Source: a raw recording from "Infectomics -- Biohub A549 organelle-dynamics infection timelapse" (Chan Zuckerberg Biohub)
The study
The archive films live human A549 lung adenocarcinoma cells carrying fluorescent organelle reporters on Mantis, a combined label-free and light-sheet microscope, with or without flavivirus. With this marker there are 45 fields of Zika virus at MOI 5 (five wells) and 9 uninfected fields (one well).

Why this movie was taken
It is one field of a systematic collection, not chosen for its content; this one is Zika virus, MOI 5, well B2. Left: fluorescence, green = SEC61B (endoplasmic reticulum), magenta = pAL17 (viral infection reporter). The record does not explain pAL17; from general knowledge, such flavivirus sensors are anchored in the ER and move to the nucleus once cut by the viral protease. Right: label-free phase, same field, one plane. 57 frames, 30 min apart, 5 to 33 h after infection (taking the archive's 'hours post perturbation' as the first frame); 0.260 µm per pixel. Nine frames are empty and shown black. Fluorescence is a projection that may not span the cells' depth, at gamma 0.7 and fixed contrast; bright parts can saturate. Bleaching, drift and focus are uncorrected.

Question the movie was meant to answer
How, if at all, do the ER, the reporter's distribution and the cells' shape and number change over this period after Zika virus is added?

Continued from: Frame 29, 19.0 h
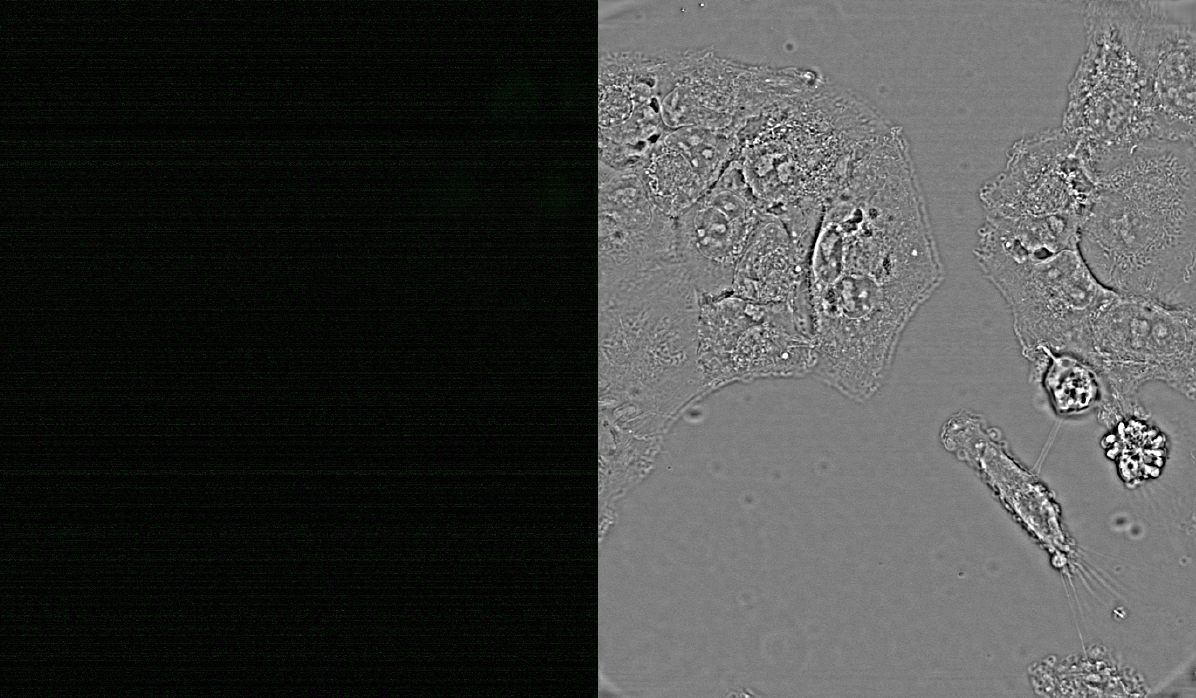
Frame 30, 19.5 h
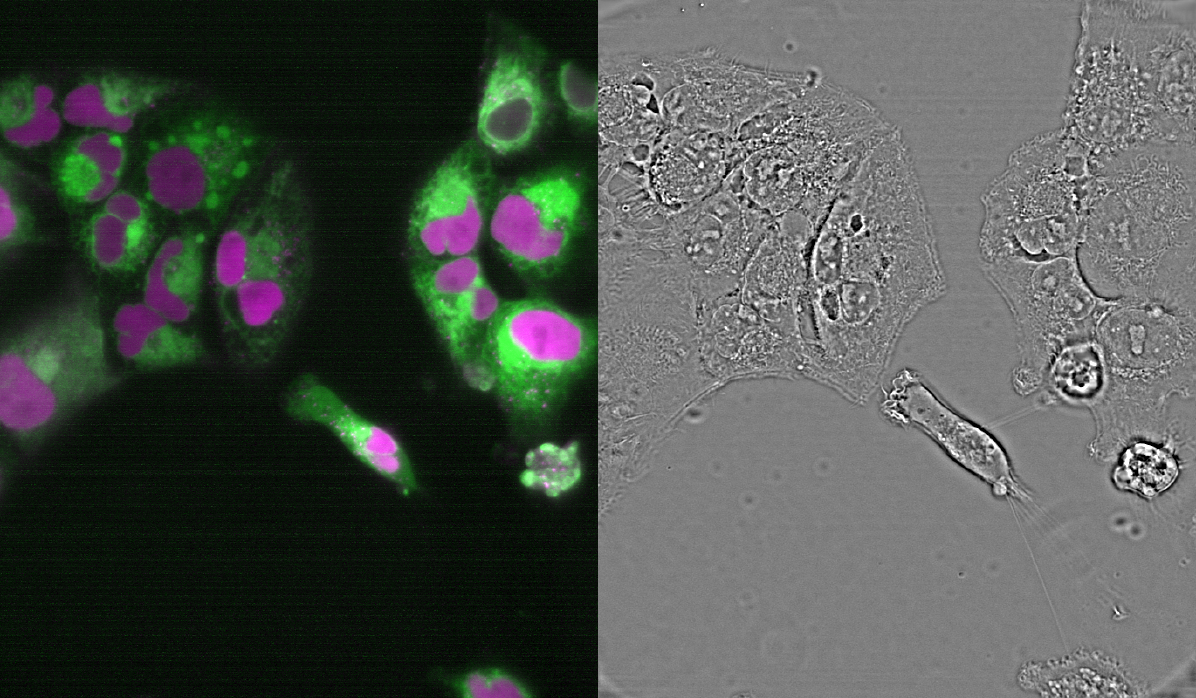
Reporter signal returns and shows that infection-like changes persist in most cells but not all. pAL17 fills most nuclei, and dense SEC61B masses still press into several, keeping them notched or lobed. The top daughters' nuclei remain dark inside smooth SEC61B outlines about 2.5 h after division, so slow import is now an unlikely explanation. Uncut reporter is likelier, from absent or earlier infection.

The rosette beside the gap has not respread an hour after collapsing, which favours apoptosis over blebbing division. It tightens into a compact cluster, with SEC61B-rich blebs around mixed contents and no distinct nucleus. The older rounded corpse against the neighbour is only faint in both reporters; it may have leaked its contents or lie partly outside the imaged depth.

The elongated lower-edge daughter crawls on, its ruffled front reaching the corner of the left island. It keeps two strongly pAL17-positive nuclear profiles and a bright juxtanuclear ER patch, so neither feature has stopped migration.

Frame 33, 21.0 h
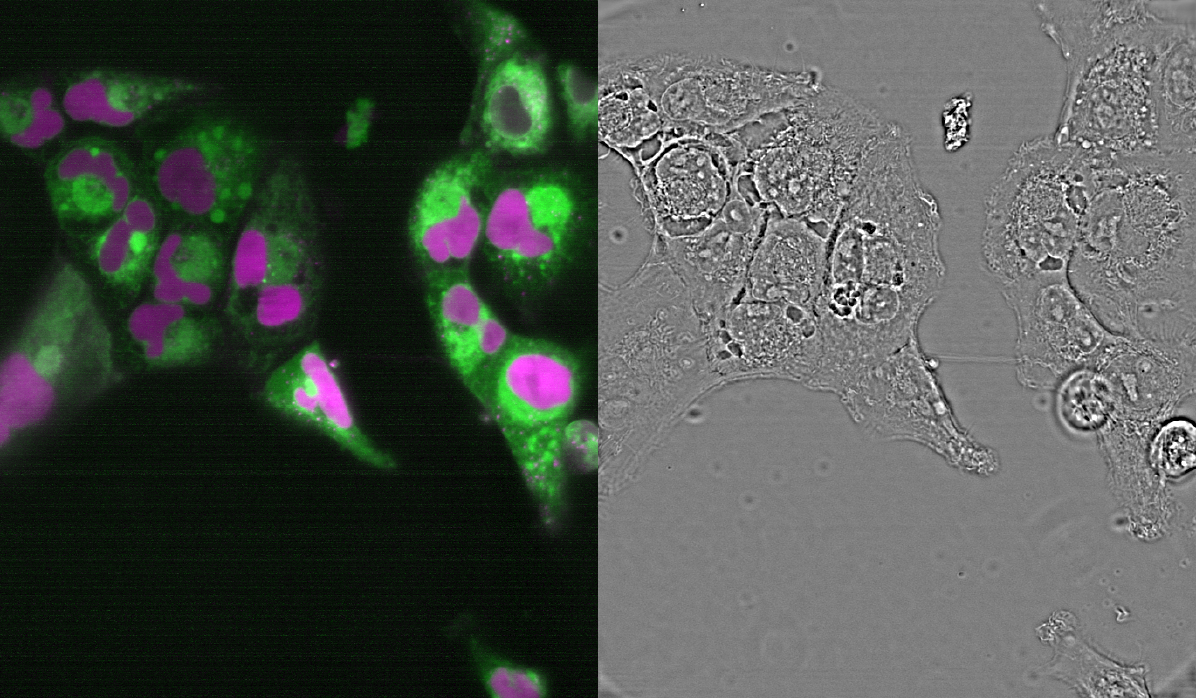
The lower-edge daughter re-enters the island: it shortens on contact at 20.0 h, then flattens into a triangle beside the paired-nuclei cell. Its pAL17-filled nucleus goes from a cluster of lobes to a long bar with a side lobe hooked around the bright ER mass. My two nuclear profiles at 19.5 h were therefore probably lobes of one nucleus, squeezed by the narrow cell body and this mass.

In the island, the upper daughter of the triangular cell now has a C-shaped nucleus around a rounded SEC61B mass, where it was a simple bar at 18.0 h, as expected if a growing juxtanuclear viral compartment displaces it; the upper daughter of the notched-nucleus cell keeps a similar shape. The neighbour with the large nucleus extends a lower process where SEC61B resolves into globules, while its perinuclear ER stays dense.

The cell that collapsed at 18.5 h rounds into a smooth sphere and does not respread, strengthening the case for death; the older corpse above it is already smooth. That one loses most detectable reporter, through leakage or movement out of the imaged depth. The visible top daughter's nucleus stays dark about 4 h after division, making slow import very unlikely.

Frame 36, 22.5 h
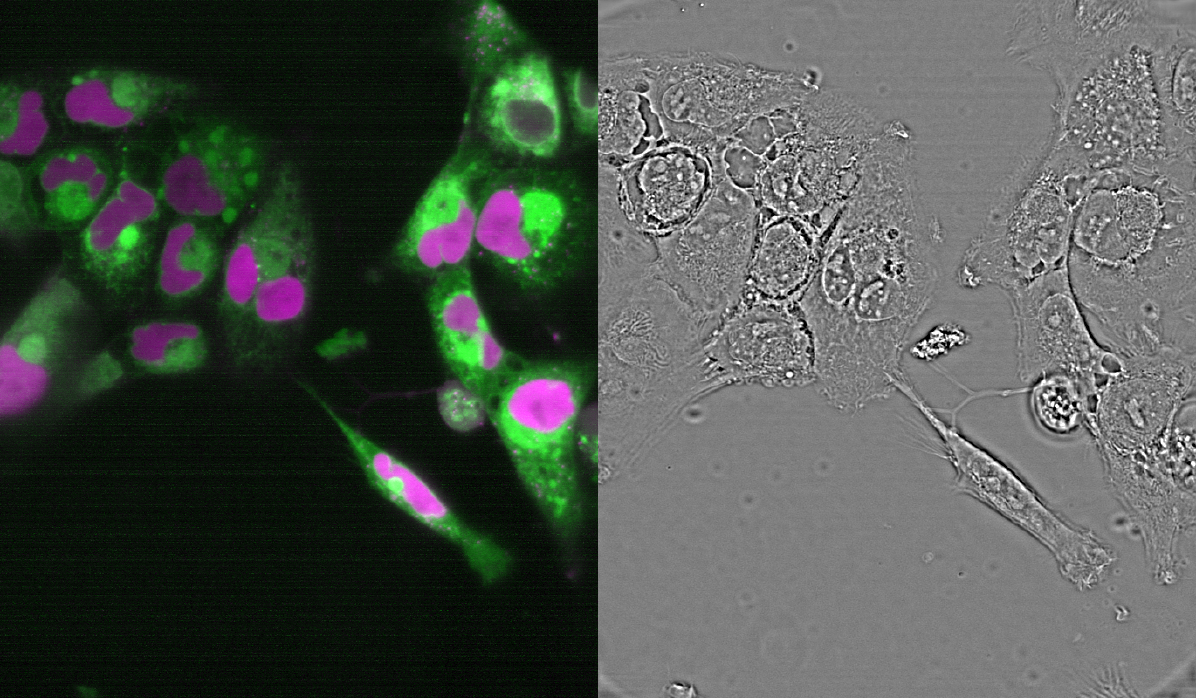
The lower-edge daughter leaves the island again, showing that strong nuclear pAL17 and a compact ER mass have not stopped its polarity or traction. From its triangular shape at 21.0 h it becomes a spindle by 21.5 h, then moves into the open space with a broad front and a tail drawn thin by 22.5 h. Its nucleus stretches along the cell and is pinched where the persistent SEC61B mass presses on it, probably from narrow confinement plus a stiff inclusion. In the upper island, separate pAL17-positive profiles join into one elongated nucleus, so lobing is partly reversible even beside dense ER.

The rounded body beside the gap shows granular SEC61B and some pAL17 again, so I now favour movement out of the imaged depth over leakage for its earlier loss of signal. It still has not respread. A branched, faintly pAL17-positive membrane thread runs from it toward the migrating cell's tail, probably a stretched retraction fibre.

The visible top daughter's nucleus remains dark about 5.5 h after division.

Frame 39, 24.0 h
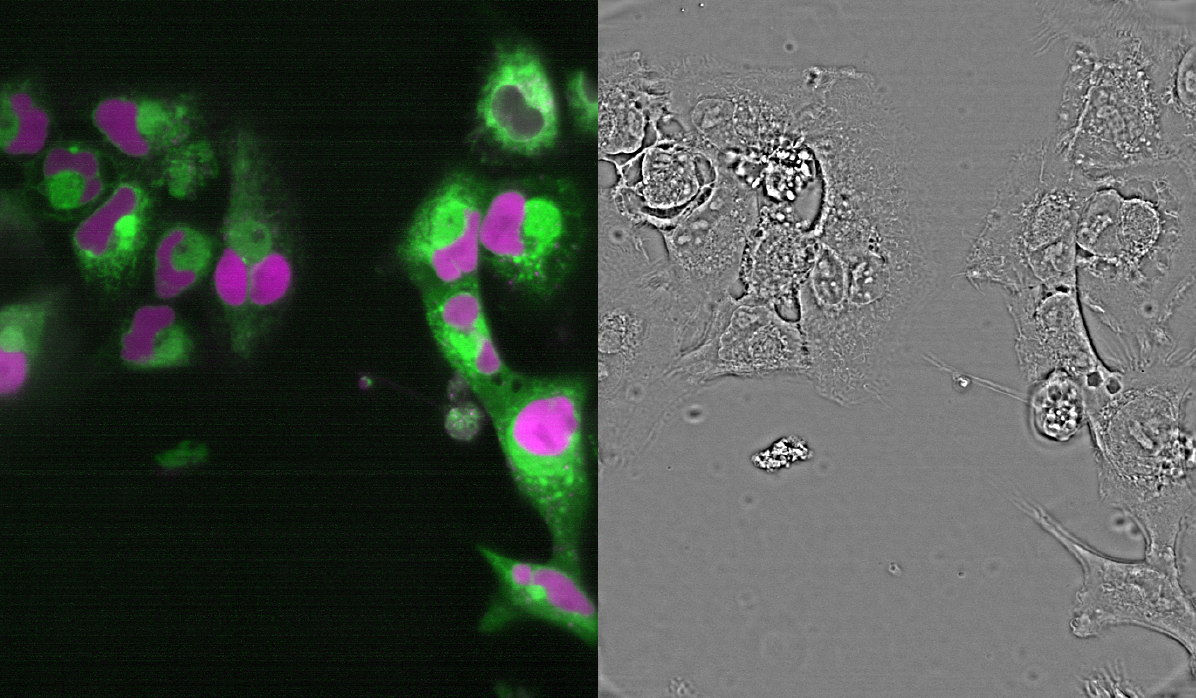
Another infected-looking cell dies, this time inside the left island. The upper-island cell with scattered SEC61B globules loses its pAL17-filled nucleus between 22.5 and 23.0 h and becomes a cluster of refractile blebs, which stays compact and does not respread by 24.0 h. Apoptosis is likely. Its globular ER and nuclear pAL17 make a viral contribution plausible, but neighbours with denser ER masses and brighter nuclei survive, so neither sign predicts death on its own.

The migrating daughter frees its tail from the island by 23.0 h and briefly remains tied to the rounded dying body. By 23.5 h that thread has parted, leaving a reporter-containing bead, probably membrane gathered as it recoiled. By 24.0 h the cell broadens and touches the large-nucleus neighbour's lower process, its own nucleus still pinched beside the ER mass. The dying body shows a reporter-free vacuole, then two lobes.

The visible top daughter's nucleus remains low in pAL17 about 7 h after division, but is notched beside dense ER, possibly early remodelling.

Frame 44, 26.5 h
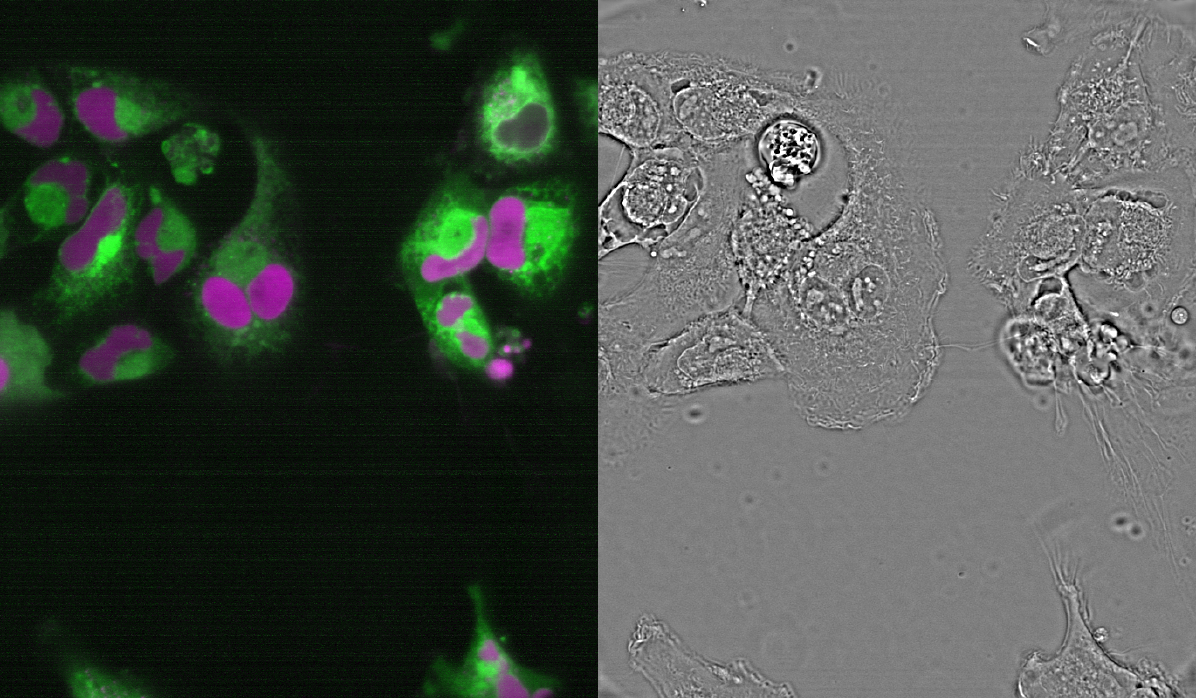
The cell with the brightest pAL17-filled nucleus now collapses. The large-nucleus neighbour is still spread at 26.0 h, with its nucleus intact, but by 26.5 h it is a refractile bleb cluster trailing long retraction fibres. Apoptosis is likely, but too recent to confirm. Compact pAL17-rich spheres lie beside SEC61B-containing fragments, so nucleus and ER have probably broken into separate bodies; much of the ER signal is missing, through leakage or movement above the imaged depth. Its lower process had separated from the migrating daughter by 25.5 h, so lost contact may have contributed alongside viral stress. The cell above it shortens and its nucleus becomes indented, probably recoil after losing this attachment.

The upper-island blebbing cell rounds into a smooth-edged sphere, supporting death. The paired-nuclei cell instead spreads a broad lamella into the gap.

The visible top daughter's nucleus is bean-shaped beside dense ER yet stays low in pAL17, at about 0.7 of its cytoplasm, some 9.5 h after division. Bean-shaped nuclei also occur in uninfected fields of this dataset, so shape alone does not show infection here.

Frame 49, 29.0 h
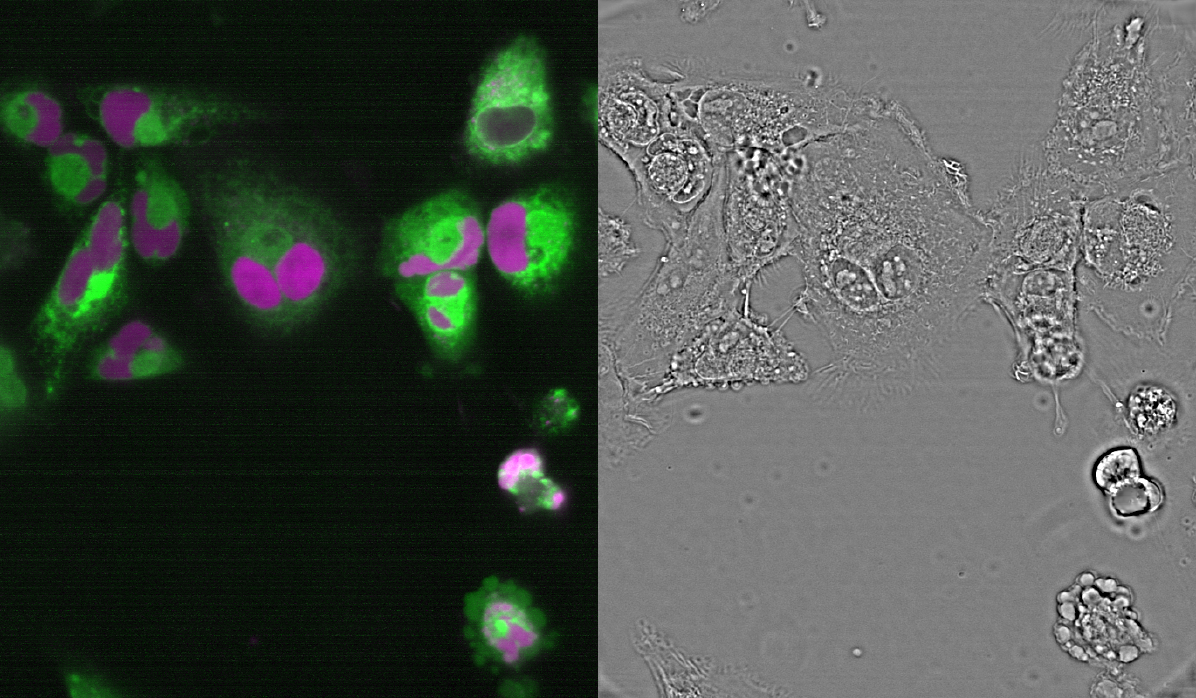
The migrating daughter collapses: it retracts to a narrow body by 27.5 h and is round with large blebs by 28.0 h. Its continuous path and its lobed, pAL17-filled nucleus beside a compact ER mass identify it. SEC61B fills its blebs while pAL17 stays in the lobed core. It has not respread by 29.0 h and apoptosis is possible, but that is only an hour.

The former large-nucleus cell detaches by 27.0 h, and its bleb cluster coalesces into smooth lobes by 28.0 h with pAL17 and SEC61B still partly segregated, so death is very likely. The upper-island corpse instead loses its refractile, smooth outline at 27.5 h and its reporters by 28.5 h, probably by secondary lysis, though clearance by neighbours is possible. The paired-nuclei cell withdraws its narrow process and spreads across the space beside it.

The top daughter's nucleus rounds out, still low in pAL17 about 12 h after division. Its bean shape was therefore reversible, which weakens my viral-remodelling reading.

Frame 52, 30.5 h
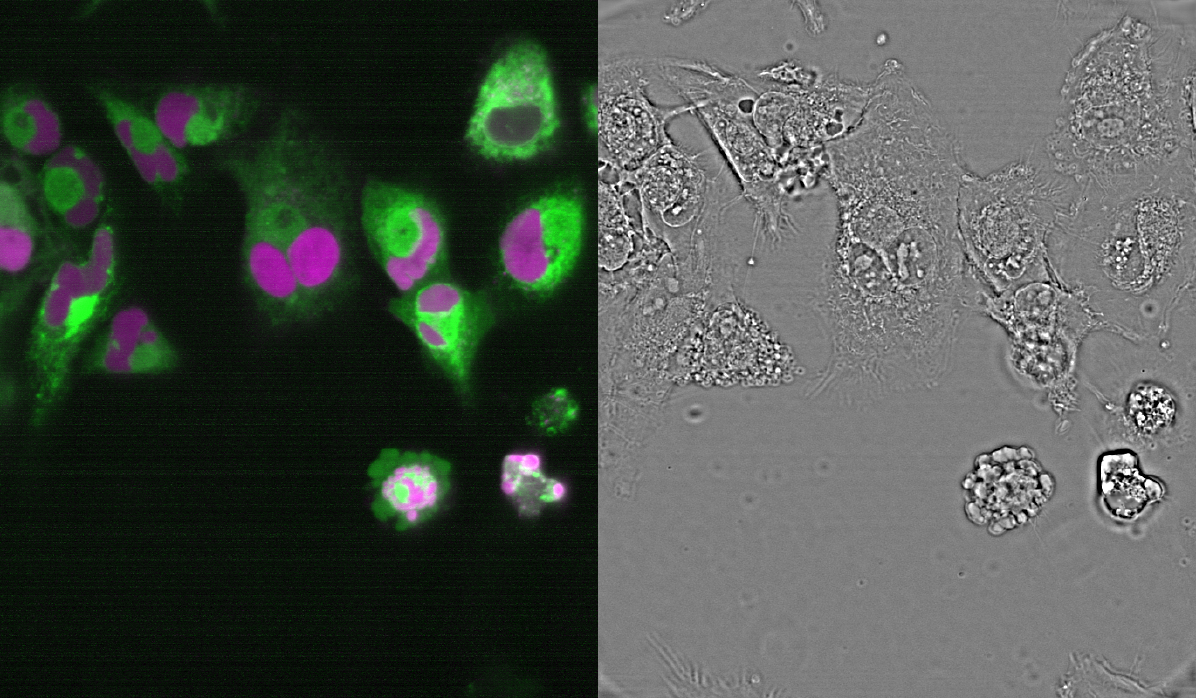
The collapsed migrating daughter does not behave like an inert corpse: it travels about 43 µm in 1.5 h, two body widths, as a blebbing sphere. At 29.5 h it stretches toward a thick tail that thins to a thread by 30.0 h and is gone at 30.5 h, as if it pulls on an attachment while blebs push elsewhere. Sustained actomyosin contraction with weak adhesion would do this; recoil or drift of a loosened body could add to it. Its nucleus is changing too. The pAL17-rich lobed core stretches at 29.5 h and by 30.5 h is a cluster of small round bodies around the compact SEC61B mass, while diffuse SEC61B still fills the blebs. Apoptotic fragmentation would look like this, but so would herniation of a nucleus squeezed between contracting cortex and ER mass, and 2.5 h after rounding its reporters have not leaked out. Its fate is open. In the neighbouring corpse the pAL17-rich lobe also divides into smaller spheres.

Survivors remain motile. The upper daughter of the triangular cell's division, with its C-shaped nucleus, loses its tether to its sister by 30.0 h and pulls upward, probably through released tension. Dense ER masses persist beside indented, pAL17-filled nuclei. The top daughter's nucleus stays low in pAL17 about 13.5 h after division.

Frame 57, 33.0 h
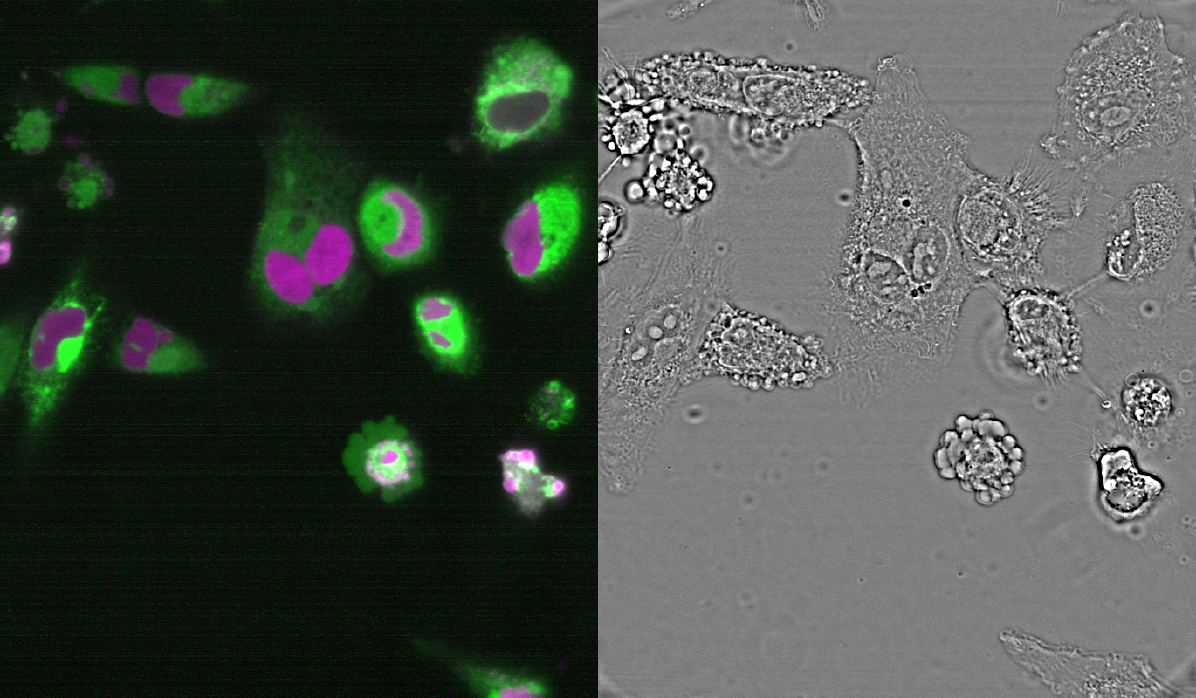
The collapsed migrating daughter is alive: it respreads from a blebbing sphere into a spindle by 31.5 h, then rounds and blebs again by 33.0 h. This reversible collapse fits actomyosin contraction alternating with adhesion. Its pAL17 stays in a beaded cluster of small bodies throughout, consistent with micronuclei; failed mitosis or herniation of the deformed nucleus could produce these, and both remain guesses.

Left-island cells collapse in succession. The left-edge cell breaks into blebs by 31.5 h and the one above by 32.5 h. The upper daughter of the notched-nucleus cell, its crescent nucleus wrapped around a round SEC61B mass for more than ten hours, narrows, then blebs by 33.0 h, losing its pAL17-filled nuclear outline. Shared viral stress or lost contacts could contribute; death is likely but unconfirmed. The triangular cell's upper daughter, which has a similar C-shaped nucleus, survives beside its upper-island neighbour as one of a pair of spindles.

The small cell below another crescent-nucleus cell beside the gap contracts around its dense SEC61B. The paired-nuclei cell stays spread, and the top daughter's nucleus remains low in pAL17 about 16 h after division, at 0.6 of its cytoplasm, a level seen in uninfected fields of this dataset. Cell-to-cell differences are strong through 33 h.

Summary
These A549 cells build an ER network, divide and migrate, while pAL17 reports a change of state that uninfected cells of the same dataset do not show. At 5 h the cells are spread, SEC61B fills the cytoplasm around mostly smooth nuclei, and pAL17 is mainly cytoplasmic, at about half that level in nuclei. From 9.5 to 13 h pAL17 accumulates in many nuclei, including nuclei of cells that have not divided. Mitosis, at about 10 to 17.5 h, releases the reporter, and most pAL17-positive lineages reload it within about an hour, so it is probably soluble and imported. SEC61B condenses beside one nucleus by 11 h and beside several by 16 h; by 24 h many nuclei are crescents or lobes around dense ER. This resembles the Zika compartment known from other work, a juxtanuclear and often ring-shaped ER mass beside a bean-shaped nucleus [PMC8699624], but no viral marker confirms it. These cells still divide and crawl. Cells collapse at 15 h, 18.5 h, 23 h, 26.5 h, 28 h and 31.5 to 33 h. Some become persistent corpses, one respreads, and the latest are unresolved.

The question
Read with other fields of the dataset, the movie answers most of this. pAL17 moves from cytoplasm to nuclei: the median nucleus-to-cytoplasm ratio rises from about 0.5 (5 h) to 1.4 (13 h), 3 (18.5 h) and nearly 5 (24 h). A Zika field from another well follows the same course, whereas two uninfected fields stay at about 0.3 to 0.6, apart from small early samples, although their cells divide too. ER becomes more concentrated in the Zika fields and not in the uninfected ones. Uninfected fields grow until cells cover nearly everything; here cover rises from about 40% to 55% by 21 h and then stalls, and flat islands become separated, narrowed or blebbing cells (33.0 h). Cell number follows no simple trend, because divisions add cells, deaths remove them, and others cross the field edge. So nuclear pAL17 and ER condensation are tied to adding Zika. Limits remain: the uninfected fields come from one well, no viral antigen is imaged, and the cause of each death is not shown. At 19.0 h, fluorescence is missing, so only shape can be read.

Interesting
1. One daughter born at about 17 h keeps its nucleus low in pAL17 through 33 h, at 0.6 to 0.8 of its cytoplasm, within the range of uninfected cells. It may be uninfected, restricting the virus or infected late. I am confident of the difference but not its cause. Staining for NS3 and double-stranded RNA after imaging would separate these.

2. Nuclear pAL17 and the ER mass do not keep a fixed order. The paired-nuclei cell fills its nuclei by 11 h, well before a clear ER patch, but the notched-nucleus cell has dense ER and a crescent nucleus at 11 h while its nuclear pAL17 is still below its cytoplasmic level. Uneven reporter amount or cleavage could explain this; so could natural ER clustering. The order in these two cells is clear; the mechanics are a guess. Correlative electron microscopy, protease inhibition and lamin imaging could test this.

3. The migrating daughter rounds and blebs at 28 h, travels about 43 µm in 1.5 h while its nuclear pAL17 fragments, respreads by 31.5 h, then blebs again by 33 h. Collapse is therefore not always death. I am confident of the respreading, but not whether the bodies are micronuclei. A caspase reporter, DNA dye and ROCK inhibition would help.

